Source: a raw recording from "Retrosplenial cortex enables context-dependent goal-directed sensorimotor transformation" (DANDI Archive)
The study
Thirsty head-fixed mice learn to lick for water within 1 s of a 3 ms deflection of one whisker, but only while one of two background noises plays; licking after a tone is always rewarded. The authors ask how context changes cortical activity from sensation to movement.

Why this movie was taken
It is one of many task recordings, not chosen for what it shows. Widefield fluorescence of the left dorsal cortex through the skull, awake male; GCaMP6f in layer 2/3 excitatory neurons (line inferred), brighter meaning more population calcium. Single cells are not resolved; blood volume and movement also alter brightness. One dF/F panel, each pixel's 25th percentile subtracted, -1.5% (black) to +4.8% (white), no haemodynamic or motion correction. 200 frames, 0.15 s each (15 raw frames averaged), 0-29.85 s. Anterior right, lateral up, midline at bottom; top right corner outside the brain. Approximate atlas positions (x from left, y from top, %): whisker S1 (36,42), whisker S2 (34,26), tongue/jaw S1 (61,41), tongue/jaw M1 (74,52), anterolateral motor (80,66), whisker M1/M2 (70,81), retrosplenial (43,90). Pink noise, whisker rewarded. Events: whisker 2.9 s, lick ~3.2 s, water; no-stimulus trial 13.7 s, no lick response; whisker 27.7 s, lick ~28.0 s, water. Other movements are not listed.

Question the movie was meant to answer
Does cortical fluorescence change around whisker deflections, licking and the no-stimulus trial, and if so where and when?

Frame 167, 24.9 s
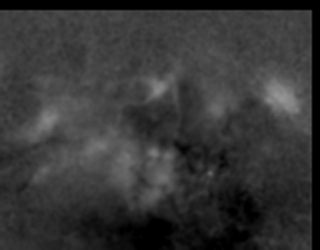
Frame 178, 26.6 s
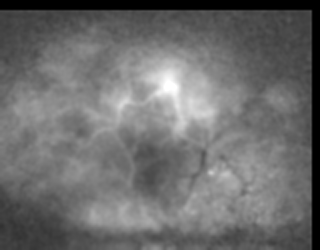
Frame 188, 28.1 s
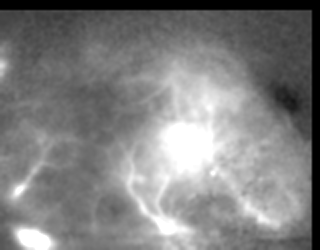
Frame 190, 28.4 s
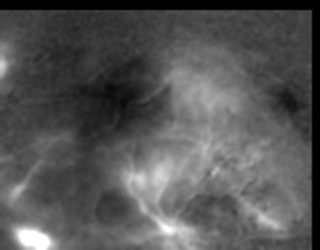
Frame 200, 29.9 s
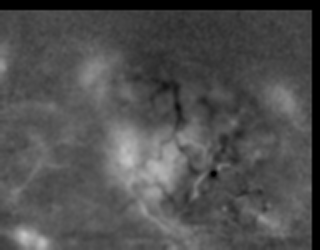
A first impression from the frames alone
After the second lick, whisker cortex darkens while its neighbouring surface vessel is still bright; the vessel turns dark later. Seen: at 28.4 s whisker S1/S2 is diffusely dark up to a sharp edge marked by a still-bright vessel. By 28.9 s a vessel of that same course is strongly dark. Whisker cortex also darkened within about half a second of the first lick, although dark lines were already present then. The unlisted bursts near 17.0 and 23.9 s show no equally deep, immediate whisker darkening. Established: dilating arterioles normally precede or accompany a local blood-volume increase, and a dark vessel is what more haemoglobin would give. Inference: tissue darkening before the visible artery dilates is hard to explain by that artery alone. It makes brief suppression of layer 2/3 whisker neurons during rewarded licking more plausible. Delayed capillary blood after the 26.7 s whisker activity, or tissue shift, remains possible.

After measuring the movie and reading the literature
Whisker cortex dims before its surface vessel darkens
After both licks in this clip the glow over a mouse's whisker cortex faded about 0.2 to 0.4 seconds before nearby surface vessels turned dark, but this order held at only four of six licks measured in two mice and also occurred without a recorded lick, so it does not show that licking silences whisker neurons.

What is missing comes first. The claim of suppression needs blood-corrected signal, spikes, raw-rate timing and many licks; none was available. The tests that could be run went partly against it.

The order the first reader described is real in this clip, at 2 of 2 licks. At lick 2 whisker S1 drops from +2.5% at 27.90 s to -1.3% at 28.50 s, while the nearby trunk is still brighter than its flanks at 28.35 s and clearly dark from 28.65 s. With six mask settings the tissue leads by 0.29-0.36 s, and at lick 1 by 0.14-0.27 s.

The vessel was not idle: its contrast began falling with the tissue, and 'bright' is relative to a percentile. The oblique branch at the edge is a bright line beside a dark one, and this pattern rises with a movement-linked flare. A small tissue shift contributes.

Counted across movies, the tissue leads at 4 of 6 GCaMP licks in two mice; at the other two the vessels are slightly first. In the GFP lick both fall together. Among five falls without a recorded lick two are tissue-first, one of them with a longer lead than either lick here. So the order is neither constant after licks nor special to them.

The lead argues against the visible vessel as the starting cause at these two licks, and tissue is bright again at 29.55 s with the trunk still dark. I infer that much of the early fall is calcium. But whisker cortex was at the 94th percentile of its clip before lick 2, so offset of ongoing and whisker-evoked activity gives most of that drop. Against this, lick 1 started lower yet went deeper. The deep dip is missing at 3 of 3 licks of the same mouse's other session, and equal or larger falls occur without recorded licks. GFP falls faster, so speed does not exclude blood.

Processing matters. Zero is the clip's 25th percentile, so 'below zero' is not below rest. Averaging to 0.15 s makes a 0.2 s lead barely resolved. Clipping hides the depth. Without blood or motion correction, all three sources share one brightness. Averaging alone should not reverse an order measured in the same frames.

I keep offset of raised calcium, shaped by blood and movement (about 60%), and suppression at about 15%. The source passages read do not report it. The nearest opened paper, PMC8285666, has a fast decrease in orofacial cortex before licking. What is left as new is a single-trial timing order that repeats incompletely.

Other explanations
1. Active suppression of whisker layer 2/3 neurons during licking, about 15%. For: whisker-centred fall at 2 of 2 licks here; lick 1 goes deepest from a modest level; return near the end of the movement marker in this clip. Against: deep dip in 0 of 3 licks of the same mouse's other session; recovery there does not follow the marker; order at only 4 of 6 licks and also at 2 of 5 falls without a recorded lick; zero is a percentile, not rest.
2. Blood volume in vessels other than those measured, delayed from earlier activity, about 15%. For: GFP falls 9.2% in 0.9 s and up to 3.7% in 0.3 s, so speed does not exclude blood; 2 of 6 licks are slightly vessel-first. Against: GFP tissue and vessels fall together (0.0 s), a no-lick movie is vessel-first by 0.7 s, unlike the two licks here.
3. Movement or pressure change as sole cause, about 10%. For: branch shift pattern and midline flare start with the fall. Against: the GFP lick brightens tissue first; flares at 8.0 and 17.0 s have no equal fall.

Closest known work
Nearest: PMC8285666 (opened, passages): same laboratory, widefield whisker-to-lick task. Same: rapid local decrease, activity-independent control mice. Different: orofacial cortex, after the whisker and before licking; negative intrinsic signals about 1 s after a visual stimulus in RCaMP and tdTomato mice. Left as new: only the single-trial order of whisker-area dimming and vessel darkening after licks, inconsistent across licks.
PMC12119086 (opened, passages): GFP signal rises at locomotion onset and falls with visual stimuli through blood absorption, at sizes comparable to calcium sensors; no licking task seen.
PMC4850419 (opened, passages): whisker S1 interneurons; PV firing lower in hits than misses before licking; no layer 2/3 excitatory post-lick dip seen.
PMC8788860, PMC6859494 (opened, passages): whisker S1 activity in the detection task; no post-lick dip in passages read.
PMC5003860 (listed only): wide-field neural and haemodynamic mapping.

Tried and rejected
Automatic half-fall test on 12 falls: the lead is not tied to licks. Branch as dilation clock: rejected. Fall too fast for blood: rejected (GFP falls faster). Dip tied to the movement bout: fits here, fails in the same mouse's other session. Positive control for vessel-first order: found in the no-lick GCaMP movie. Whole-clip cross-correlation: broad, 0.67 at +1 frame, not decisive. Limits: vessel masks are dark ridges from one late frame, not identified arteries; falls without a recorded lick were selected for size and may contain unlisted movement or licking.

